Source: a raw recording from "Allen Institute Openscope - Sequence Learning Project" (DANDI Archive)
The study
Head-fixed mice on a running wheel passively watch three 2 s greyscale natural movie clips (A, B, C) while a multi-plane two-photon microscope images four visual cortical areas at two depths each. Random-order sessions come before and after training with the fixed sequence A-B-C. The study asks whether cortical neurons come to predict a learned sequence, and whether this is common to several areas.

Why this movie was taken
It is one of many recordings in the collection, not chosen for what it shows, and may be uneventful. Awake female mouse 703102 (134 days; Cux2-CreERT2;Camk2a-tTA;Ai93) expresses GCaMP6f in upper-layer excitatory neurons (brighter when a cell fires). Single plane in anteromedial visual cortex (AM), 189 µm deep; no earlier A-B-C training session on record; repeats 247-257 of 500, 25 min into the session. Left: fluorescence. Right: dF/F against each pixel's median in this clip, 0% black to +74% white; flickering speckle is noise. Clips run back to back (B at 0.8 s, C at 2.8 s, A at 4.8 s, and so on). The mouse runs throughout, at about 42-64 cm/s (3 s means). 142 frames over 59.32 s, about 0.42 s apart, each averaging 4 raw frames, so fast events are blurred. Pixels 1.21 µm; motion-corrected by the authors, cropped, shrunk, smoothed, fixed contrast.

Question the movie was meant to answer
Which cells, if any, change in fluorescence during the repeated sequence, when, and does any change relate to particular clips or to running?

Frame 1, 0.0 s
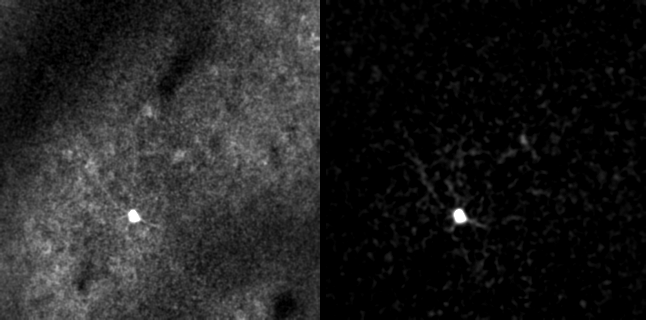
The tissue is layer 2/3 of mouse area AM, a higher visual area that is known from other work to combine visual input with signals related to movement and behavioural state. Its pyramidal cells receive visual drive from V1 and thalamus and feedback from other cortex, while local inhibition keeps most of them quiet at any moment. When one spikes, voltage-gated channels admit calcium, GCaMP6f binds it and brightens within tens to hundreds of milliseconds, then dims as calcium is pumped out, so a burst leaves a longer-lasting glow. The recording asks whether such events follow clip A, B or C, or instead running, which is continuous here and so gives little contrast with rest.

Activity is now sparse, near the end of clip A. One neuron is strongly active: its soma saturates the dF/F scale, at least 74% above its own median, and calcium is also raised in its thin dendrites, consistent with a burst whose spikes back-propagate into them. Its firing began before the clip opens, so its trigger is unknown. A much fainter rise lies in a small structure further off, perhaps a weakly active cell or process. The remaining neuropil is near baseline, and the dark bands are probably shadows of overlying blood vessels.

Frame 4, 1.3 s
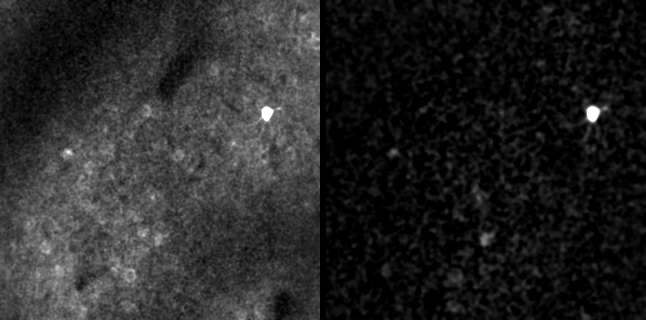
Activity passes from one small set of neurons to another as clip A gives way to B, with single cells bursting briefly rather than the population firing together. The first neuron stops firing: its calcium is lower by 0.4 s and nearly cleared by 0.8 s, and its dendrites dim first, probably because thin processes hold less calcium and clear it faster. A neighbour flares at 0.4 s and is faint one sample later, suggesting only a short burst.

Around the switch to B, a distant neuron starts to rise and by 1.3 s saturates, with calcium in its proximal dendrites, so it is probably firing strongly. Another cell, beside a vessel shadow, brightens only at 0.8 s. The whole field also brightens slightly by 1.3 s, but vessel shadows gain about as much light as the neuropil, so this is better explained by stray light from the screen than by widespread input. The timing of the distant neuron fits a response to B's onset, but one transition cannot separate this from chance, and running continues throughout.

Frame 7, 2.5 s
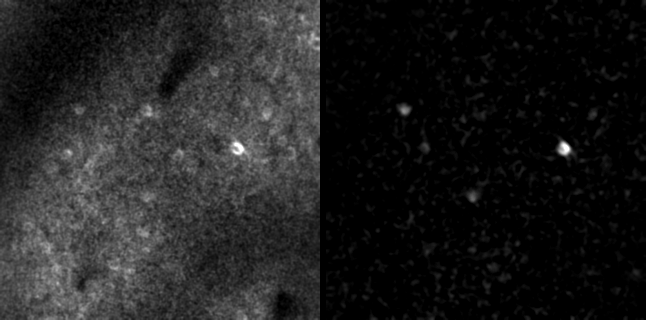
During clip B, activity again moves from cell to cell. The neuron that saturated at 1.3 s has lost its dendritic signal by 1.7 s, and its soma is dim at 2.1 s and almost at baseline by 2.5 s. This quick decline suggests a burst confined to early B, with calcium then pumped out.

A second cell, on the far side of the vessel shadow, is active by 2.1 s and already fading at 2.5 s. A third, near the first, switches on between 2.1 and 2.5 s. Its ring shape reflects GCaMP in cytoplasm around a darker nucleus, and a faint process suggests that spikes are reaching its proximal dendrites. A weaker cell rises alongside it.

The uniform glow of early B has gone, as expected if it followed the screen's brightness. Cells firing at different moments could be tuned to different parts of B, but spontaneous bursts would look similar; steady running alone does not explain the timing.

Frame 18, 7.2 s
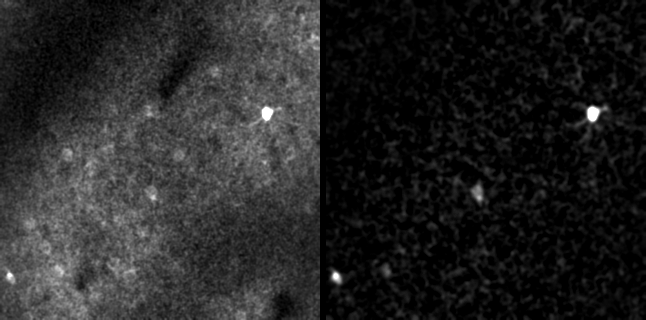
Two groups of cells now repeat their places in the sequence, the first evidence of clip-locked firing. Shortly after B returns at 6.8 s, one neuron saturates and calcium fills several dendrites, consistent with a strong burst whose spikes back-propagate. It is the same soma that fired just after B's previous onset, and it is quiet at every sample in C and most of A, with only a trace at 6.7 s, which favours drive around B's onset over steady running.

Late A repeats as well. The neuron that was bursting as the movie opened fires again at 5.9-6.3 s, joined at 6.3 s by the neighbour that flared at 0.4 s. Both have faded by 7.2 s, when a different central cell and one at the tissue edge are active with the early-B neuron. The soma beside the vessel shadow that brightened at 0.8 s does so again at 6.7 s.

Between these, the ring-shaped cell peaks at 2.9 s and clears by 3.8 s, another neuron bursts late in C at 4.2 s, and a third fires just after A begins, at 5.0 s. These have one appearance each, so their preference is unknown.

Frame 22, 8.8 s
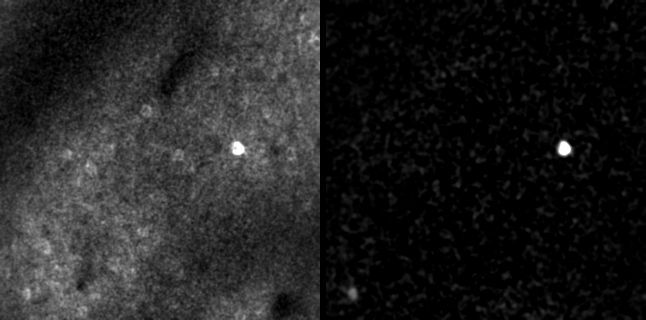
The order of firing within clip B may be repeating. The early-B neuron stops bursting: its dendrites lose their calcium signal by 7.6 s while its soma still glows, and the soma is dim by 8.0 s and at baseline by 8.4 s, as after B's previous onset. The two other active cells also fade by then, while a small structure, perhaps a process or a partly captured soma, is active only at about 8.0-8.4 s. The cell across the vessel shadow that fired at 2.1 s also rises weakly at 8.0 s.

The ring-shaped cell near the early-B neuron then rises faintly at 8.4 s and saturates at 8.8 s. It also switched on at 2.1-2.5 s, so both rises came roughly 1.5 s after B began. That favours drive by a late part of B. Because the rise precedes C's onset, C's images cannot have started it; anticipation of C remains possible after many repeats, but B and C are not separable here. No dendrites are clear.

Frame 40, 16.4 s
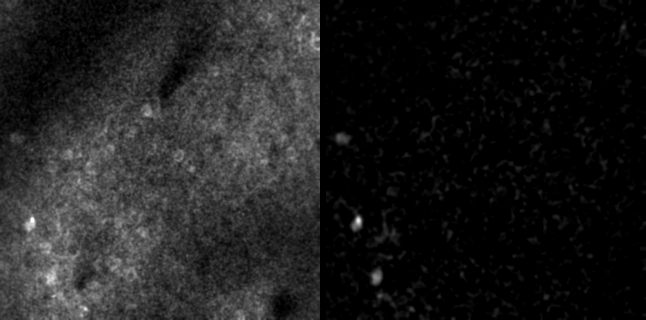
Different neurons are now recurring at set points through the whole sequence, which strengthens a clip-locked account over random bursting. The early-B neuron fires for a third time: it saturates at 13.0 s, just after B's onset, with calcium in a proximal dendrite, stays bright at 13.5 s and is fading by 13.9 s, when mid-B brings only weak rises. The ring-shaped cell, silent by 10.1 s, saturates at 14.7 s after a faint start at 14.3 s, its third appearance, and again before C's images can act.

The late-C neuron that fired at 4.2 s bursts at 10.1-10.5 s and again at 16.4 s. A dimmer cell near the vessel shadow accompanies it each time, so the two probably share input. The neuron that fired as A began at 5.0 s also returns at 10.9 s.

The late-A pair fires a third time at 12.2 s, but only at about half its earlier strength, and the soma beside the lower vessel shadow follows at 12.6 s. Continuous running alone does not explain this roughly 6 s recurrence, but the fixed order leaves image tuning and prediction inseparable.

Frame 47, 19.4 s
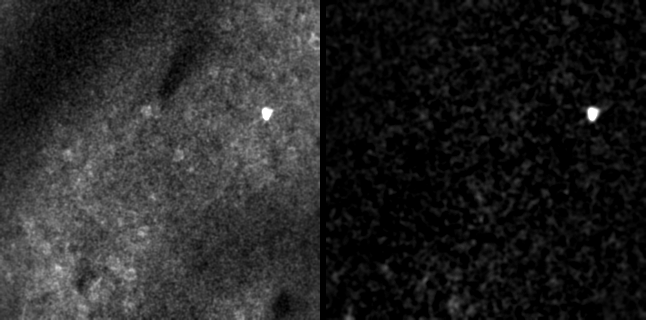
The pair of cells that fires late in clip A has recurred for a fourth cycle, and activity then passes to the early-B neuron. The late-C cells are nearly clear by 16.8 s, when two somata are strongly active as A begins; one of them also fired at A's onset at 5.0 and 10.9 s. Two more peak at 17.2 s, and all have faded by 17.7 s, so each probably fired only a short burst. At 18.1 s the first member of the late-A pair saturates with calcium in thin processes, and its partner peaks at 18.5 s. This repeats the order at 0.0-0.4 s, and spacing of about 6 s fits shared, clip-locked drive better than chance.

The pair has almost cleared by 18.9 s, just after B's onset, as the early-B neuron rises with the soma beside the lower vessel shadow; the early-B neuron saturates by 19.4 s, with little visible dendritic calcium. Averaging blurs its exact onset, so neither a response to B nor anticipation late in A is excluded. Running continues throughout and does not explain this ordering.

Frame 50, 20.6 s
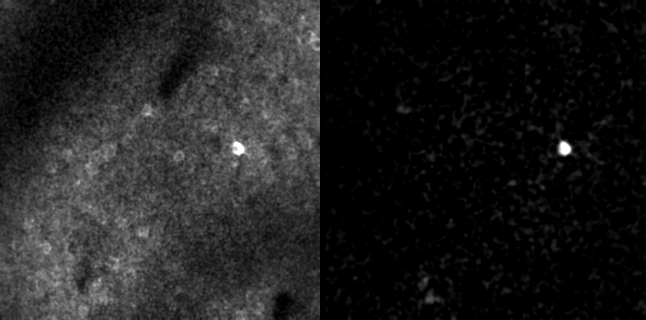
Clip B again ends with a strong burst in one neuron, and activity reaches it through a similar order of cells. The early-B neuron stops bursting after 19.4 s: its soma is a dim ring at 19.8 s and near baseline by 20.2 s, as calcium is pumped out. In mid-B, a small elongated structure beside the lower vessel shadow is active at 19.8-20.2 s. It lies far from the one active at 8.0-8.4 s and had no counterpart in earlier B clips, so it is probably an irregular event. The weak soma by the larger shadow peaks at 20.2 s, as it did at 2.1, 8.0 and 14.3 s, so this mid-B response does recur. Both are faint by 20.6 s.

The ring-shaped cell, silent at 20.2 s, then saturates at 20.6 s, with its darker nucleus still visible, active around the B-to-C switch in a fourth cycle. The rise comes about when expected for late B, though averaging may include C's first moments. Recurrence about every 6 s favours clip-locked drive over steady running, but cannot separate late-B images from anticipation of C.

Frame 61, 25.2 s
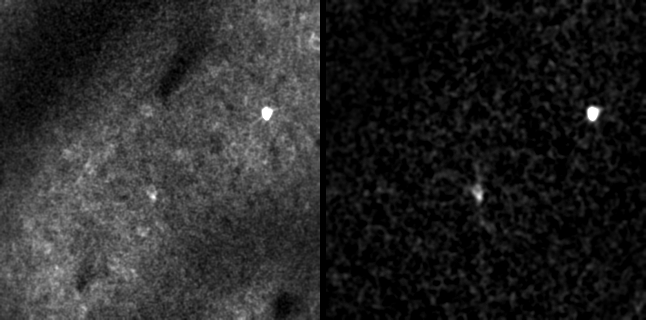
The network has stepped through another full cycle, and its recurring bursts have returned on schedule. The ring-shaped cell stops firing and is only a faint glow by 21.5 s, when two other somata are active early in C; one of them, near the vessel opposite the late-C group, has fired at this point in every cycle. Both are near baseline by 22.3 s, as the late-C neuron at the tissue edge bursts for a fourth time with weaker companions, fading by 22.7 s. A neuron that fired just after A's onset at 17.2 s is strongly active at 23.1 s.

Few cells are active at 23.6 s, but the first of the late-A pair saturates at 24.0 s, about 1.1 s into A, and its partner peaks at 24.4 s. This is their fifth appearance. By 25.2 s they have cleared and the early-B neuron saturates beside the ring-shaped cell's site, while a different central cell shows calcium in thin processes, probably dendrites; it also accompanied B's onset at 7.2 s. Repetition strengthens clip-locking over steady running, but the fixed order still hides whether images or prediction drive it.

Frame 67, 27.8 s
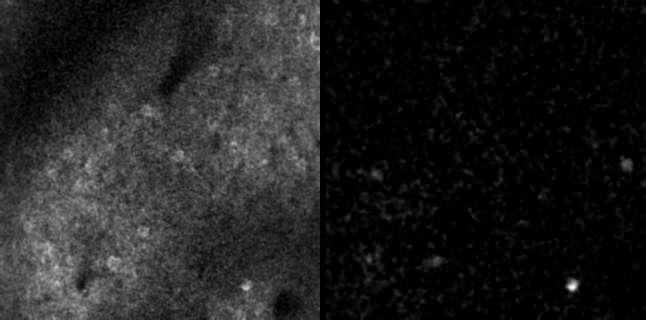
The late-B burst has returned for a fifth cycle, again starting before C begins. The early-B neuron stops firing: its soma dims at 25.7 s and is near baseline by 26.1 s, while the central dendrite-like signal also fades. Mid-B recruits only weak rises, two near the upper vessel shadow and one in the small structure that was active at 8.0-8.4 s. At 26.5 s the ring-shaped cell brightens around its dark nucleus, then saturates at 26.9 s, about when C begins, and is faint by 27.3 s. This repeats the 8.4-8.8 s onset, so C's images probably do not trigger it; late-B images or anticipation of C remain possible.

Several other cells join at 26.5 s, including a cluster far from the ring-shaped cell, and mostly fade by 26.9 s, suggesting brief shared input. During C, a neuron beside the vessel opposite the late-C group rises at 27.3 s and strengthens by 27.8 s. It is the cell that has fired early to mid C in each earlier cycle, not the late-C companion. A few weak somata join it, so firing remains sparse and ordered despite continuous running.

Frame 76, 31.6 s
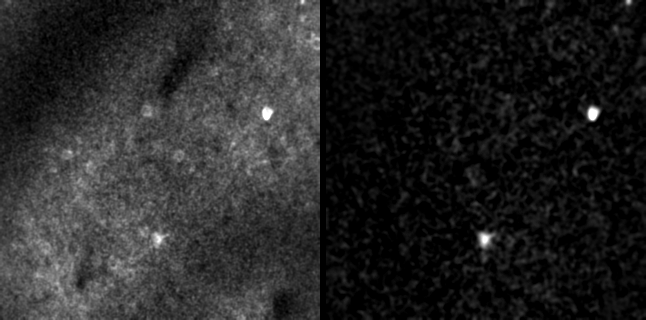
The network completes another cycle on schedule, with late-A firing giving way to an early-B burst. The late-C neuron at the tissue edge fires only modestly at 28.2 s, and it and the C cell on the opposite side are near baseline by 28.6 s. At 29.0 s, just after A begins, the neuron that fired at A's onset at 5.0, 10.9 and 16.8 s saturates, and it is faint by 29.4 s. It was silent at 22.9 s, so its response is strong but not obligatory.

The late-A pair is active at 30.3 s for a sixth time, again at less than half its usual strength, as at 12.2 s, and has cleared by 31.1 s. Then the early-B neuron saturates with calcium in several dendrites, as expected if spikes back-propagate. By 31.6 s its dendrites have dimmed while its soma still glows. A separate cell with short processes, distinct from the central one seen at 25.2 s, is still gaining calcium and last rose just after B's onset at 1.3 s. Recurrence again favours clip-locked input over steady running, but image drive and prediction remain inseparable.

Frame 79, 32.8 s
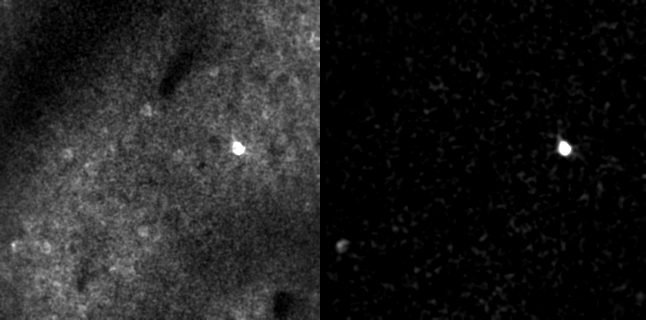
The late-B burst has returned for a sixth cycle, again building before clip C can act. By 32.0 s the early-B neuron and the cell with short processes have both dimmed, and both are at baseline by 32.4 s. That cell was still rising from 31.1 to 31.6 s while the early-B neuron was already saturated, so it probably fired slightly later after B's onset.

Mid-B again recruits little: the soma by the upper vessel shadow is barely raised at 32.4 s. At that time the ring-shaped cell brightens modestly around its dark nucleus, then saturates at 32.8 s with calcium in a short proximal process, consistent with a few spikes leading into a strong burst. The onset precedes C at 32.9 s, as at 8.4 and 26.5 s, so late-B images or anticipation of C probably start it. A weaker soma far across the tissue joins only at 32.8 s. Activity remains sparse, and steady running offers no reason for this timing.

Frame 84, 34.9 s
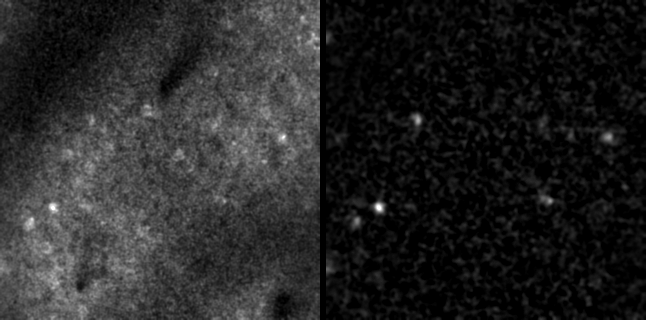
Clip C draws in a succession of sparse, short bursts, ending with a strong one in late C. The ring-shaped cell has probably stopped firing by 33.2 s, when its cytoplasm still glows around the dark nucleus, and it is near baseline by 33.7 s. Two other somata are active at 33.7 s and gone at the next sample. They are the two that fired at this point in C at 21.5 s, so this brief early-C response recurs.

At 34.1 s the late-C neuron at the tissue edge rises, saturates at 34.5 s and is dim by 34.9 s. It is the same soma that fired at 4.2, 10.5, 16.4, 22.3 and 28.2 s, so it has now fired late in six successive C clips. A faint, elongated signal beside the lower vessel shadow accompanies it, possibly a dendrite.

Its neighbour, which fired just after A's onset at 17.2 and 23.1 s, and three weaker, scattered cells appear at 34.9 s. Clip A begins at this sample, so late-C input or anticipation of A is as plausible as a response to A's first images.

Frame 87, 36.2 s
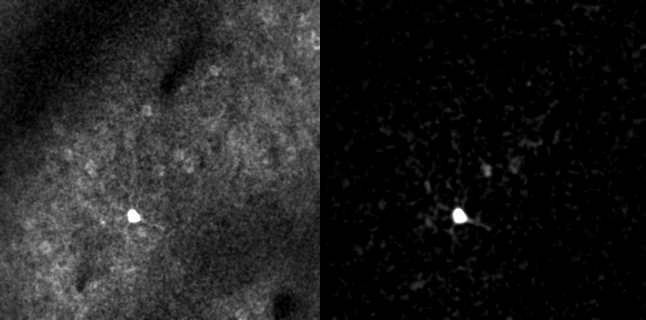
The first neuron of the late-A pair builds a strong burst from mid to late A, for a seventh time. Its soma is at baseline at 35.3 s, bright with a short process by 35.8 s and saturated at 36.2 s, when calcium fills a longer process and fainter thin ones. Firing therefore probably continued across these samples, with spikes back-propagating into the dendrites. It is the same neuron that was bursting as the movie opened. Its dendrites showed little calcium in the weak bursts at 12.2 and 30.3 s, which suggests that dendritic filling follows burst strength.

Two central somata are weakly active: one is already dimming after 35.8 s, and the other, the partner in the late-A pair, is only beginning to rise at 36.2 s, again slightly later than the first neuron.

The neuron that led at 34.9 s is still bright at 35.3 s and nearly clears by 35.8 s, so it probably kept spiking after A's onset. Steady running does not explain this succession, and seven recurrences make a spontaneous burst unlikely.

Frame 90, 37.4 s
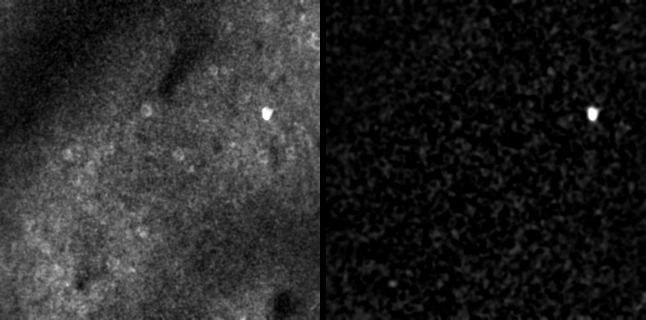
Late-A firing again hands over to one neuron that bursts early in B. The strongly bursting late-A neuron stops firing: its dendrites are losing their calcium signal by 36.6 s while its soma still glows, and only a trace remains at 37.0 s. Its partner peaks at 36.6 s, one sample after the first neuron's dendrites were fullest, so the pair keeps its order for a seventh cycle. The soma beside the lower vessel shadow, with a nearby process, also rises around the A-to-B switch, as it has in every cycle.

B begins at 36.9 s, and the early-B neuron, quiet at 36.6 s, saturates at 37.0 s and remains there at 37.4 s while the other cells clear. This is its seventh burst, now with little dendritic calcium. Its rapid rise fits drive around B's onset, but averaging leaves room for firing that began just before B. Steady running does not explain this recurring order.

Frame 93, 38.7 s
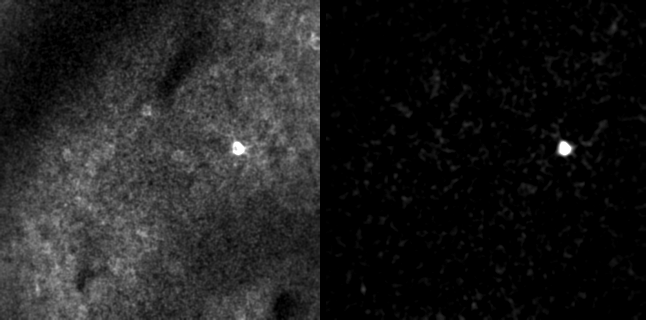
The late-B burst returns for a seventh cycle, with firing again passing from the early-B neuron through weak mid-B activity to the ring-shaped cell. The early-B neuron has stopped its burst by 37.9 s, when only a dim soma remains, and is at baseline by 38.3 s. Meanwhile the small structure at the tissue edge that was active at 8.0-8.4 and 26.5 s flares at 37.9 s and fades. A soma near it and the usual mid-B soma by the upper vessel shadow rise weakly at 38.3 s, then clear, so mid-B probably evokes only a few spikes per cell.

The ring-shaped cell shows no clear signal at 38.3 s but saturates at 38.7 s around its dark nucleus, with a faint process nearby that may be a dendrite. Averaging may include C's start at 38.9 s, but visual delay (about 0.09 s in AM and its neighbour PM [PMC10619982]) and GCaMP's rise time make C's images an unlikely trigger. Late-B images or anticipation of C remain possible. Steady running does not explain a recurrence this regular, about every 6 s.

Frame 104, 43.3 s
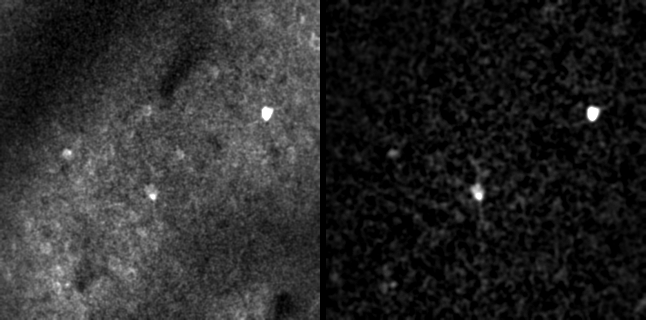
The network runs through another C-A-B cycle, with each group of cells firing near its earlier place in the sequence. The ring-shaped cell dims to a faint glow by 39.5 s, having stopped its burst, while only weak rises appear elsewhere. By 40.4 s, late in C and before A begins, several somata on the lower-vessel side are active together, two strongly, so A's images cannot have recruited them. One is the late-C neuron at the tissue edge, in its seventh burst. Most have cleared by 41.2 s, when a few other cells are briefly active around A's onset.

The first late-A neuron saturates at 42.1 s with calcium in dendrites radiating from its soma, and both members of the pair are bright at 42.5 s, an eighth late-A recurrence, alongside a branching, dendrite-like signal near the lower vessel shadow. Both are dim by 43.3 s, when the early-B neuron saturates with a faint process. A separate central cell with thin processes is also active; it did the same at 7.2 and 25.2 s but not in every cycle, so it joins B less reliably. The order persists despite steady running, but image drive and prediction remain inseparable.

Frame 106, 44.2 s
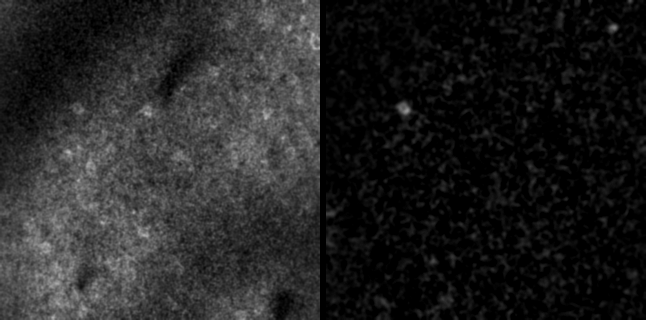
Firing evoked early in B shuts down and the network enters its usual sparse mid-B phase. The early-B neuron has probably stopped bursting soon after 43.3 s: its soma is much dimmer at 43.8 s and at baseline by 44.2 s, as calcium is pumped out. The central cell with thin processes declines in parallel, losing its processes before its body, as expected if thin dendrites clear calcium faster. A third, weaker soma has also cleared.

Two faint rises near the lower edge at 43.8 s last one sample. At 44.2 s, about 1.3 s into B, the soma beside the large upper vessel shadow is modestly active. It is the same weak mid-B cell as in earlier cycles, so even modest firing is clip-locked. A small structure near the far edge, also seen in mid-B at 8.4 and 37.9 s, brightens too. The ring-shaped cell's late-B burst is not yet visible, but earlier onsets came slightly later in B.

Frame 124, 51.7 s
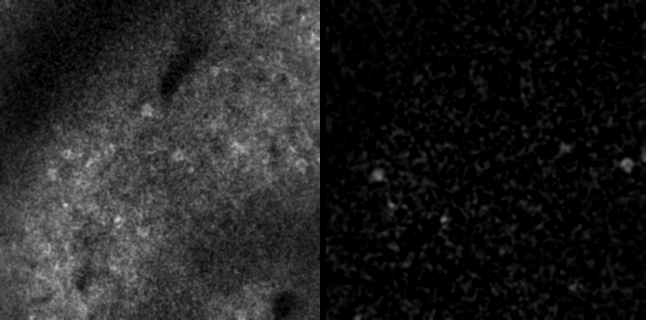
The sequence of sparse bursts persists for another cycle, with every recurring group returning on schedule. The ring-shaped cell saturates at 44.6-45.0 s, its eighth burst at the B-to-C switch and again beginning before C, and is dim by 45.4 s, when two central somata are active with it. The late-C neuron fires modestly at 46.3 s, and a neuron by the lower vessel shadow starts at 46.7 s and saturates at 47.1 s, as A begins, as it did at several earlier A onsets.

Mid-A then brings the most vigorous burst of this stretch. The first late-A neuron saturates at 48.0 s, and calcium in dendrites radiating from its soma fits back-propagating spikes; its partner peaks at 48.4 s, so the pair recurs for a ninth time. They have cleared by 49.2 s, when the early-B neuron saturates with filled proximal dendrites, joined by several cells, one with short processes.

The ring-shaped cell is bright at 50.5 s, before C, and saturates at 50.9 s for a ninth time, again consistent with late-B drive or anticipation. By 51.7 s only a trace remains, with a few weak somata.

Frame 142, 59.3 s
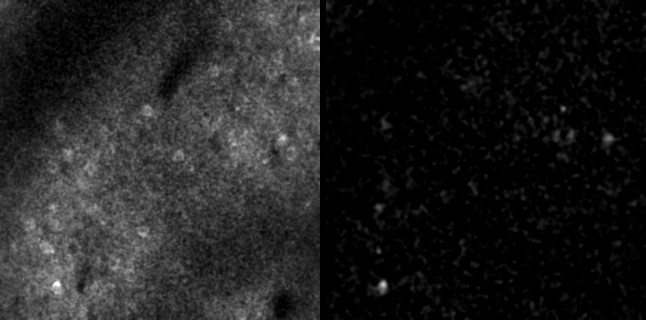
The network completes its final cycle on schedule, with every recurring group returning. The late-C neuron fires at 52.2-52.6 s. Just after A begins, at 53.0 s, one neuron by the lower vessel shadow and another across the tissue are strongly active. The latter is weakly active again at 59.3 s, 0.4 s into A, with a fading cell beside the lower shadow that had saturated at 58.9 s; the first strong neuron is not. The first late-A neuron saturates at 53.9-54.3 s with calcium in a process, while its partner is much dimmer, a tenth late-A recurrence.

The early-B neuron saturates at 55.1 s with filled dendrites and is still bright at 55.5 s, when the cell with short processes seen at 31.6 s is also active. By 56.8 s it is quiet and the ring-shaped cell saturates with faint dendritic calcium, for a tenth B-to-C switch. The late-C neuron rises at 58.1 s and saturates at 58.5 s.

Overall, a few neurons reliably follow sequence position, others only intermittently. Steady running cannot explain this timing, but fixed order still leaves image drive and prediction inseparable; random-order clips would separate them.

